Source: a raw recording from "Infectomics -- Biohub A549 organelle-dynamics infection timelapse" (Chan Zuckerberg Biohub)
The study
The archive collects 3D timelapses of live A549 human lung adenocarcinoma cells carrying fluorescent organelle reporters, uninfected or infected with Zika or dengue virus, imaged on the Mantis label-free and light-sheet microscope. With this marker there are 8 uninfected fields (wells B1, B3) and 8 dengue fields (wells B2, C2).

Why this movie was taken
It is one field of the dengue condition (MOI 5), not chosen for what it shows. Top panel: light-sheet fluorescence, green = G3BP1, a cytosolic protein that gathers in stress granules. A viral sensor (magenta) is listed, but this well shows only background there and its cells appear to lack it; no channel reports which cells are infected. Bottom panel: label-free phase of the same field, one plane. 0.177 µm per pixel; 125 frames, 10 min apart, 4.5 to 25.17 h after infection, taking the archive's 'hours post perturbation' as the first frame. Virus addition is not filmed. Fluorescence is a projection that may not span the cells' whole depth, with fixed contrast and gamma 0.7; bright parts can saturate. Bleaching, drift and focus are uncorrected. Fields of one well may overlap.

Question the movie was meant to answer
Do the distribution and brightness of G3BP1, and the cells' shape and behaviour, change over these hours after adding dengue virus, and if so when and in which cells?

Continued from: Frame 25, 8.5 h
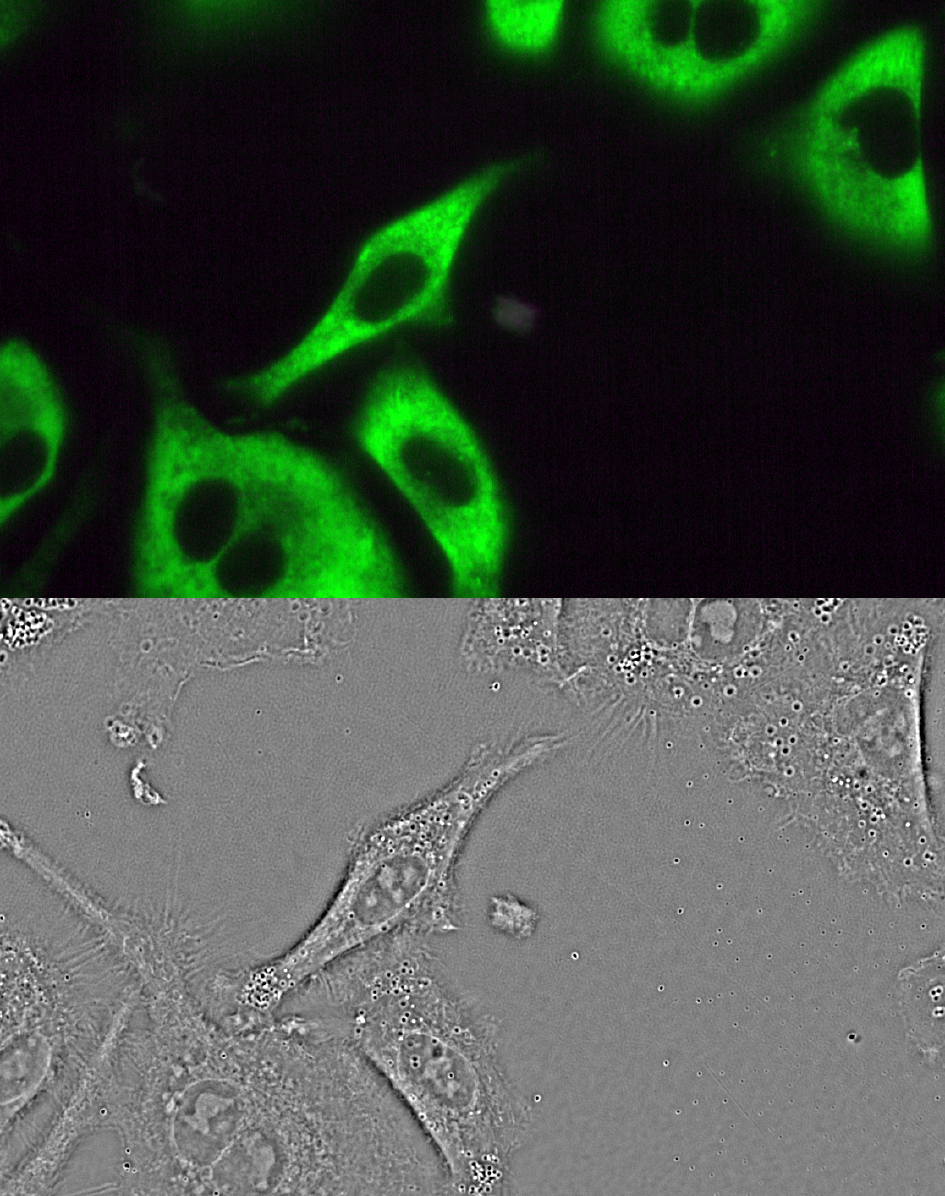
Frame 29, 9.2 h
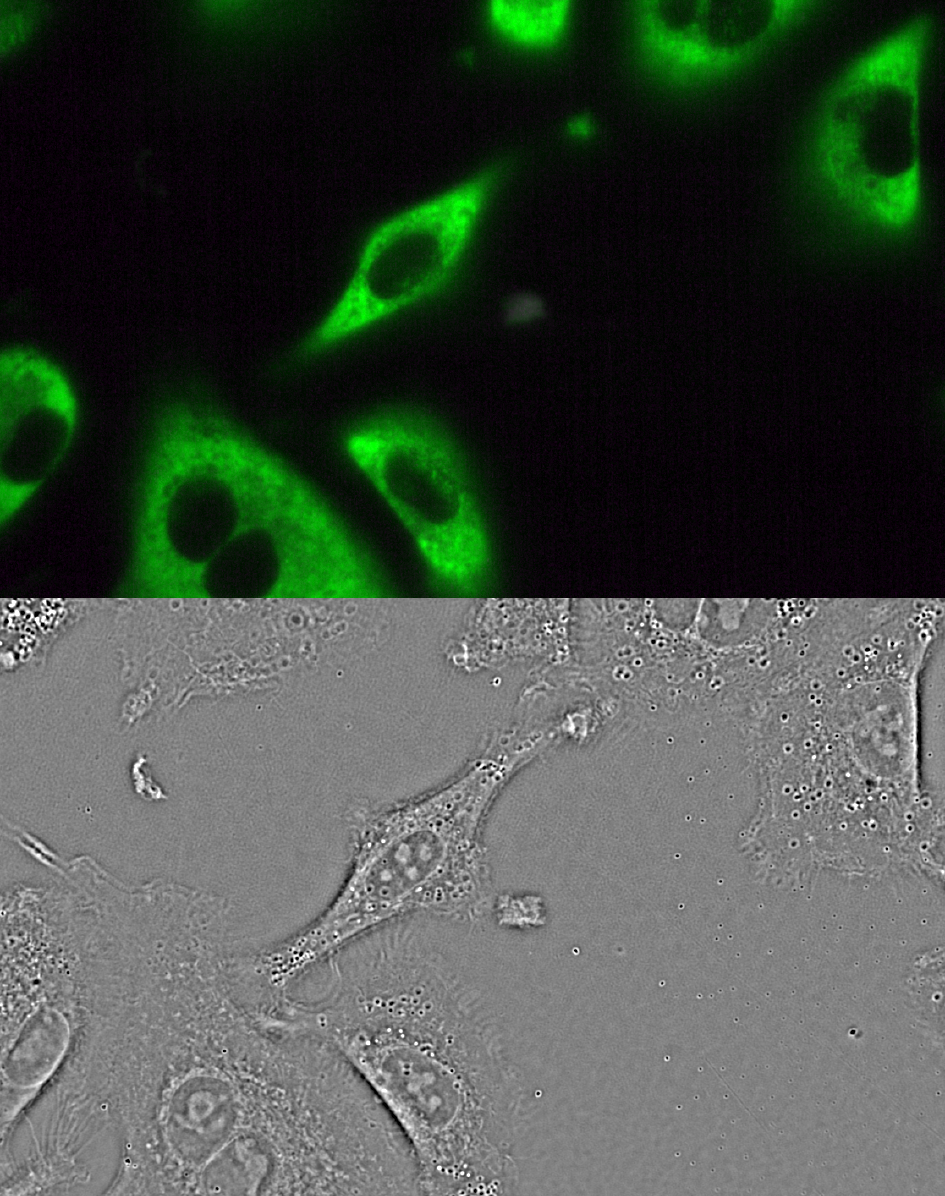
Several cells are spreading thin, sheet-like fronts. The lower binucleate cell loses most of its long strand between 8.8 and 9.2 h, and a broad lamella replaces the spiky base beside its neighbour. This suggests that adhesions on the strand let go while branched actin filled in that edge. The right-hand cell throws up a large ruffle by 8.8 h that folds back by 9.0 h, leaving a flatter lamella. The upper daughter's flank lamella reaches the nearby debris by 8.8 h and then draws back, while its far tip ruffles at the upper binucleate cell's edge.

G3BP1 patches track these ruffles, including the isolated spot at that tip, so they are probably folded cytoplasm. Its signal narrows to the cell bodies in several cells while phase shows broad margins, so a focus shift is likelier than contraction. In the lower daughter, fine G3BP1 specks appear beside the nucleus by 9.2 h. They are too small and faint to call stress granules, but worth following; cytosol squeezed between vesicles could look the same.

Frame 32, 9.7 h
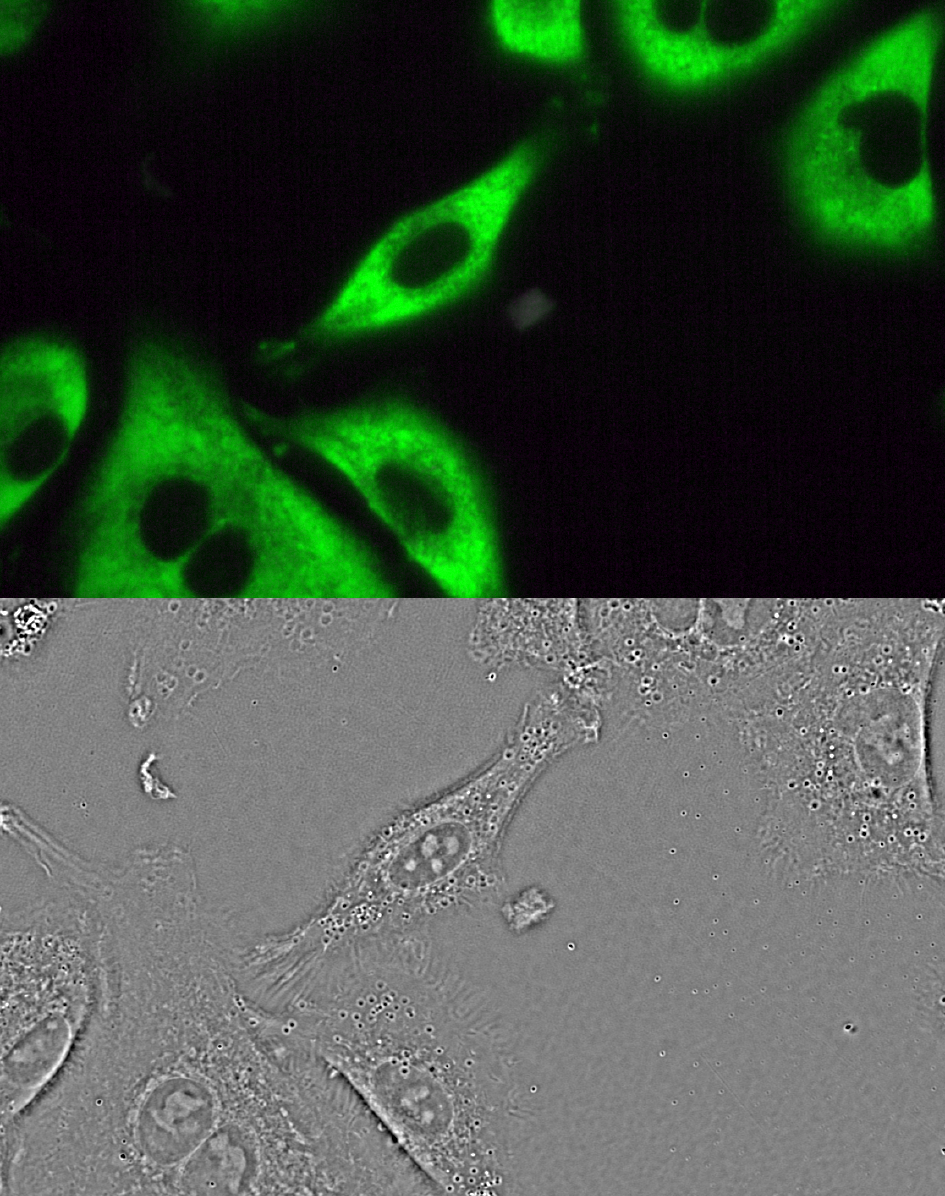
The upper daughter is being held between contacts at both ends while its sides keep testing new directions. A flank lamella reaches the debris at 9.3 h and is gone by 9.5 h, when the opposite flank ruffles briefly. Its end near its sister first stretches into a thin process, then draws back and by 9.7 h frays into a fan of fine strands, some carrying G3BP1. Adhesions probably anchor these strands as contractile cytoplasm withdraws. The other tip broadens beside the upper binucleate cell, so cytoplasm may be shifting that way.

The lower daughter extends a narrow, G3BP1-containing process along the lower binucleate cell, whose lamella has tapered from a broad sheet.

The lower daughter's perinuclear specks fade from 9.3 h and are not distinct by 9.7 h, so they did not mature into stress granules; brief condensation cannot be excluded. G3BP1 outlines broaden and narrow together across cells, supporting focus shifts over changes in abundance.

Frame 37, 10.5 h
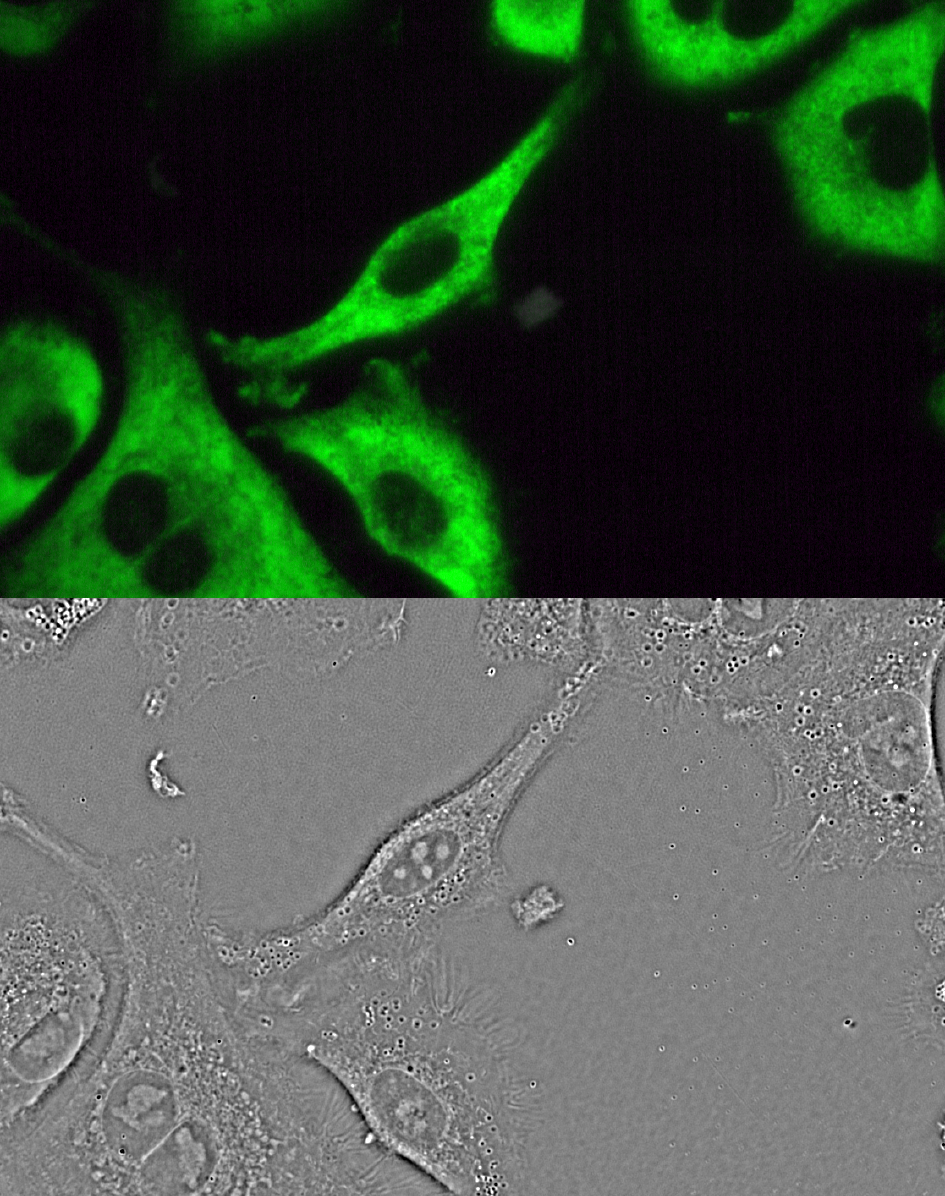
The upper daughter has swung back toward its sister, so my suggestion that cytoplasm was shifting to its other end now looks wrong. Its frayed strands consolidate into a single process by 10.0 h, which then extends along the lower binucleate cell and fills with vesicles by 10.5 h. The opposite tip, broad at 9.7 h, thins to a strand still reaching the upper binucleate cell. Adhesion there probably holds while protrusion and cytoplasmic flow favour the other end.

The lower daughter raises a G3BP1-containing ruffle toward its sister by 10.3 h. A gap widens between it and the lower binucleate cell, whose paired nuclei shift away as its body tapers into a long process, as if it is starting to move off.

The right-hand cell's margin draws in, leaving a small spike and fibres. G3BP1 in thin processes vanishes at 9.8 and 10.2 h while phase still shows them, so focus explains that. Patches near the daughters' ruffles are probably folded cytoplasm; no convincing stress granules appear.

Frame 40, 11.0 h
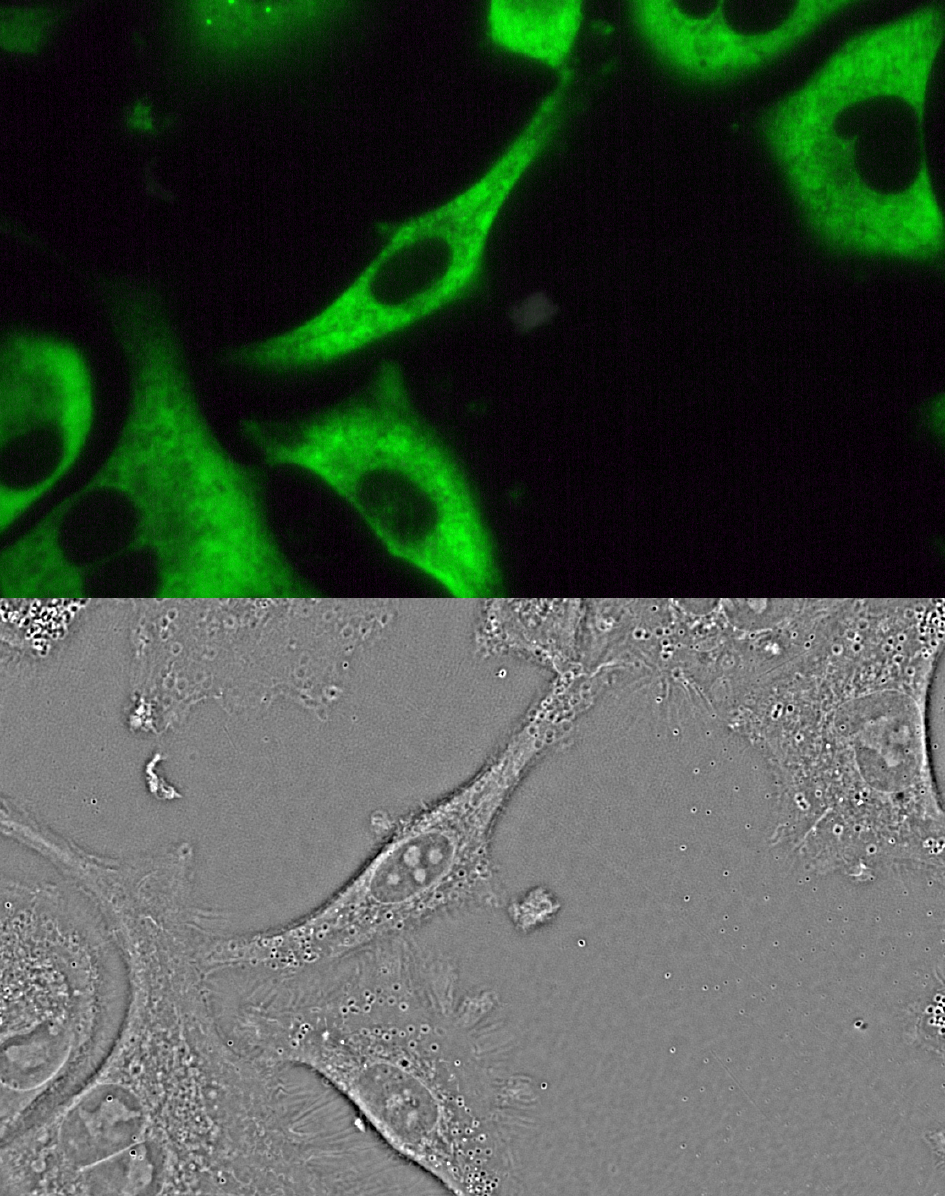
The first plausible stress-granule candidates appear in a flat cell at the upper edge of the field, which lies beyond the compact cell that the upper daughter touches and is separate from the upper binucleate cell. A few compact G3BP1 puncta stand out inside its dim cytoplasm at 11.0 h, with hints at 10.7 to 10.8 h. They lie away from its ruffling margin, so folded cytoplasm explains them poorly. Local translation arrest could be condensing G3BP1 with released mRNA, but much of the cell is out of view and a focus shift could have exposed existing spots. Persistence or growth would strengthen the case; neither would prove infection. This cell also throws up large ruffles at 10.7 h that collapse to a corner knob, whose G3BP1 patch is probably folded cytoplasm.

The G3BP1-containing ruffle between the daughters flattens and fades by 10.8 h, and the upper daughter's process smooths into a taper. The lower binucleate cell keeps moving away: its nuclei shift further and its flank withdraws, leaving probable retraction fibres. G3BP1 stays largely diffuse in the other cells.

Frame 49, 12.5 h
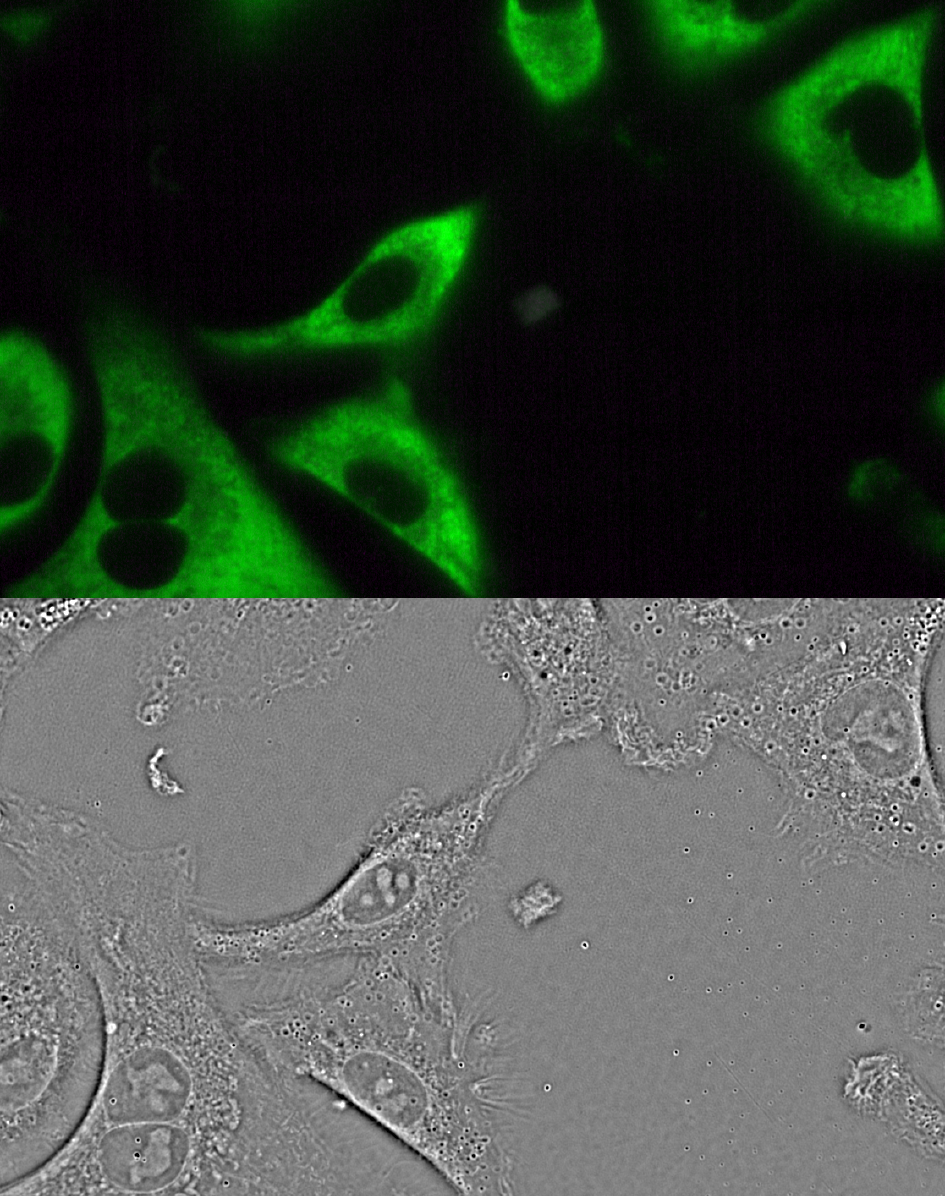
The upper daughter gives up its long hold on the cells above it. The process is still attached at 11.2 h, packs with vesicles and shortens by 11.5 h, and leaves only thin strands by 11.8 h. Myosin tension probably outlasted its weakening adhesions. The cytoplasm recoils into a compact, G3BP1-bright body, but a slender process reaches out again by 12.2 h and meets the advancing compact cell at the upper edge. The daughter also spreads a thin lamella from its flank toward its sister.

The lower binucleate cell no longer looks as if it is leaving: its paired nuclei swing back toward the daughters and line up. Near the edge of the open space, a ruffled front enters by 12.0 h.

The flat cell's puncta did not accumulate. Several persist through 11.8 h and one to about 12.2 h, then only dim, blurred G3BP1 is left as the whole cell fades, so they either dissolved or lost focus. No other cell shows convincing ones.

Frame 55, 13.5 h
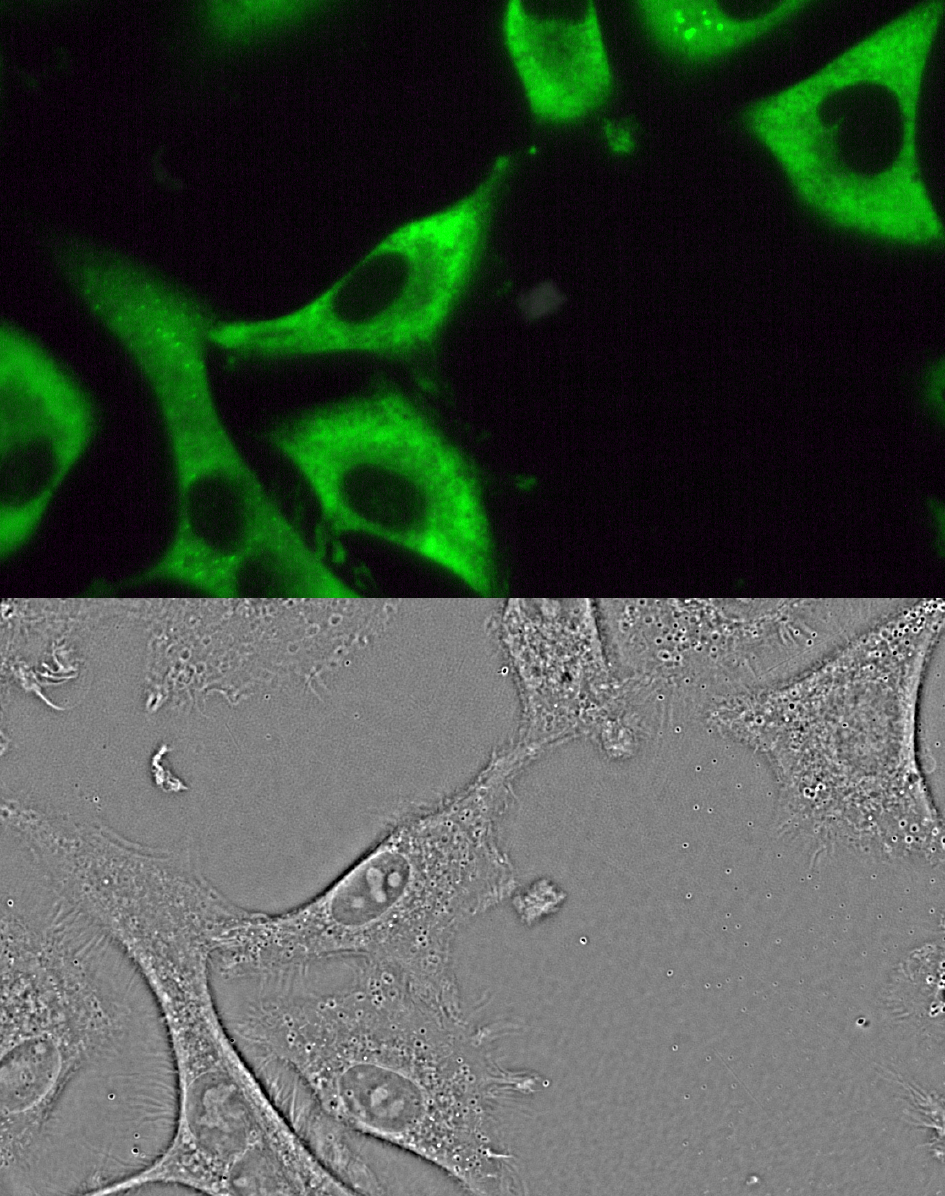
The upper binucleate cell now condenses G3BP1 into compact puncta beside its nuclear shadow, the second cell to do so. A few spots show from 12.8 to 13.3 h and several bright ones by 13.5 h, away from its margin, so stress granules are plausible. At 13.5 h thin fibres and ruffles also come into view across the field, so focus probably moved nearer the substrate and sharpened them, but the first spots precede that shift. The flat cell shows a single spot at 12.8 h, so its own candidates may have persisted out of focus rather than dissolved. Fine specks appear in the lower binucleate cell only in the sharper frame and need more caution.

That lower cell is contracting into a narrow column. Both flanks become concave from 13.0 h, its nuclei shift away from its tapering end, and retraction fibres fill the gaps to its neighbours, so myosin tension probably exceeds lateral adhesion. The lower daughter flattens and broadens. The upper daughter keeps its contact above while its flank lamella nears the debris.

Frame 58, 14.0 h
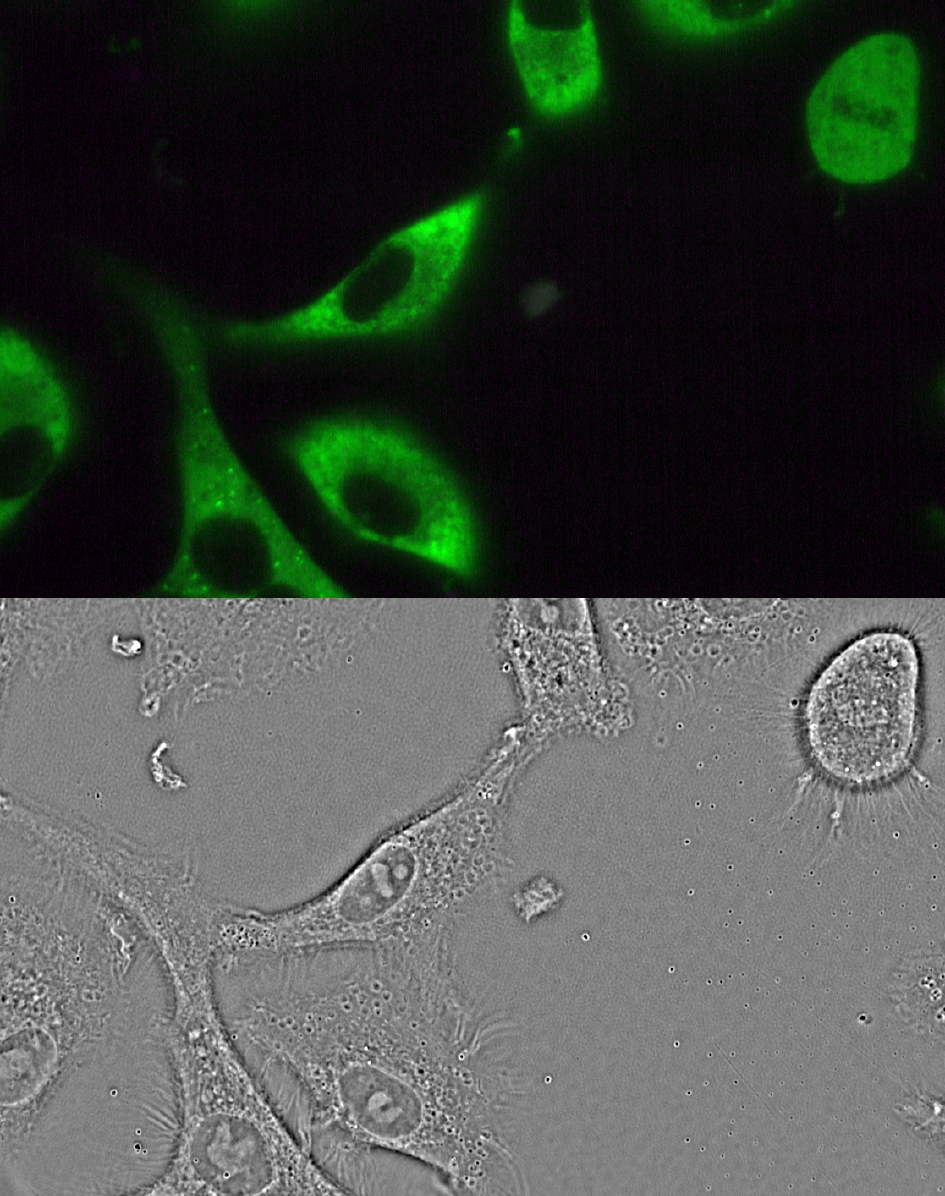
The right-hand cell, beside the open space, has entered mitosis. Its G3BP1-free nucleus, sharp at 13.5 h, has largely filled in by 13.7 h, so the nuclear envelope probably broke down and let cytosolic G3BP1 in. By 14.0 h a dark band crosses the rounded cell, most likely chromosomes aligned on a metaphase plate that exclude G3BP1. As its margins withdraw, they leave radiating retraction fibres. This cell can still enter division, though that does not reveal whether it is infected.

The lower binucleate cell's specks now deserve more weight. Small G3BP1 puncta remain scattered through its cytoplasm at every time point, even at 13.7 h when focus loses the thin surface fibres. They could be small stress granules, but most G3BP1 stays diffuse and other RNA-protein bodies are possible. The upper binucleate cell's puncta blur at 13.7 h, sharpen at 13.8 h and blur again by 14.0 h, supporting persistence with changing focus.

The upper daughter withdraws its flank lamella from the debris but keeps its contact above.

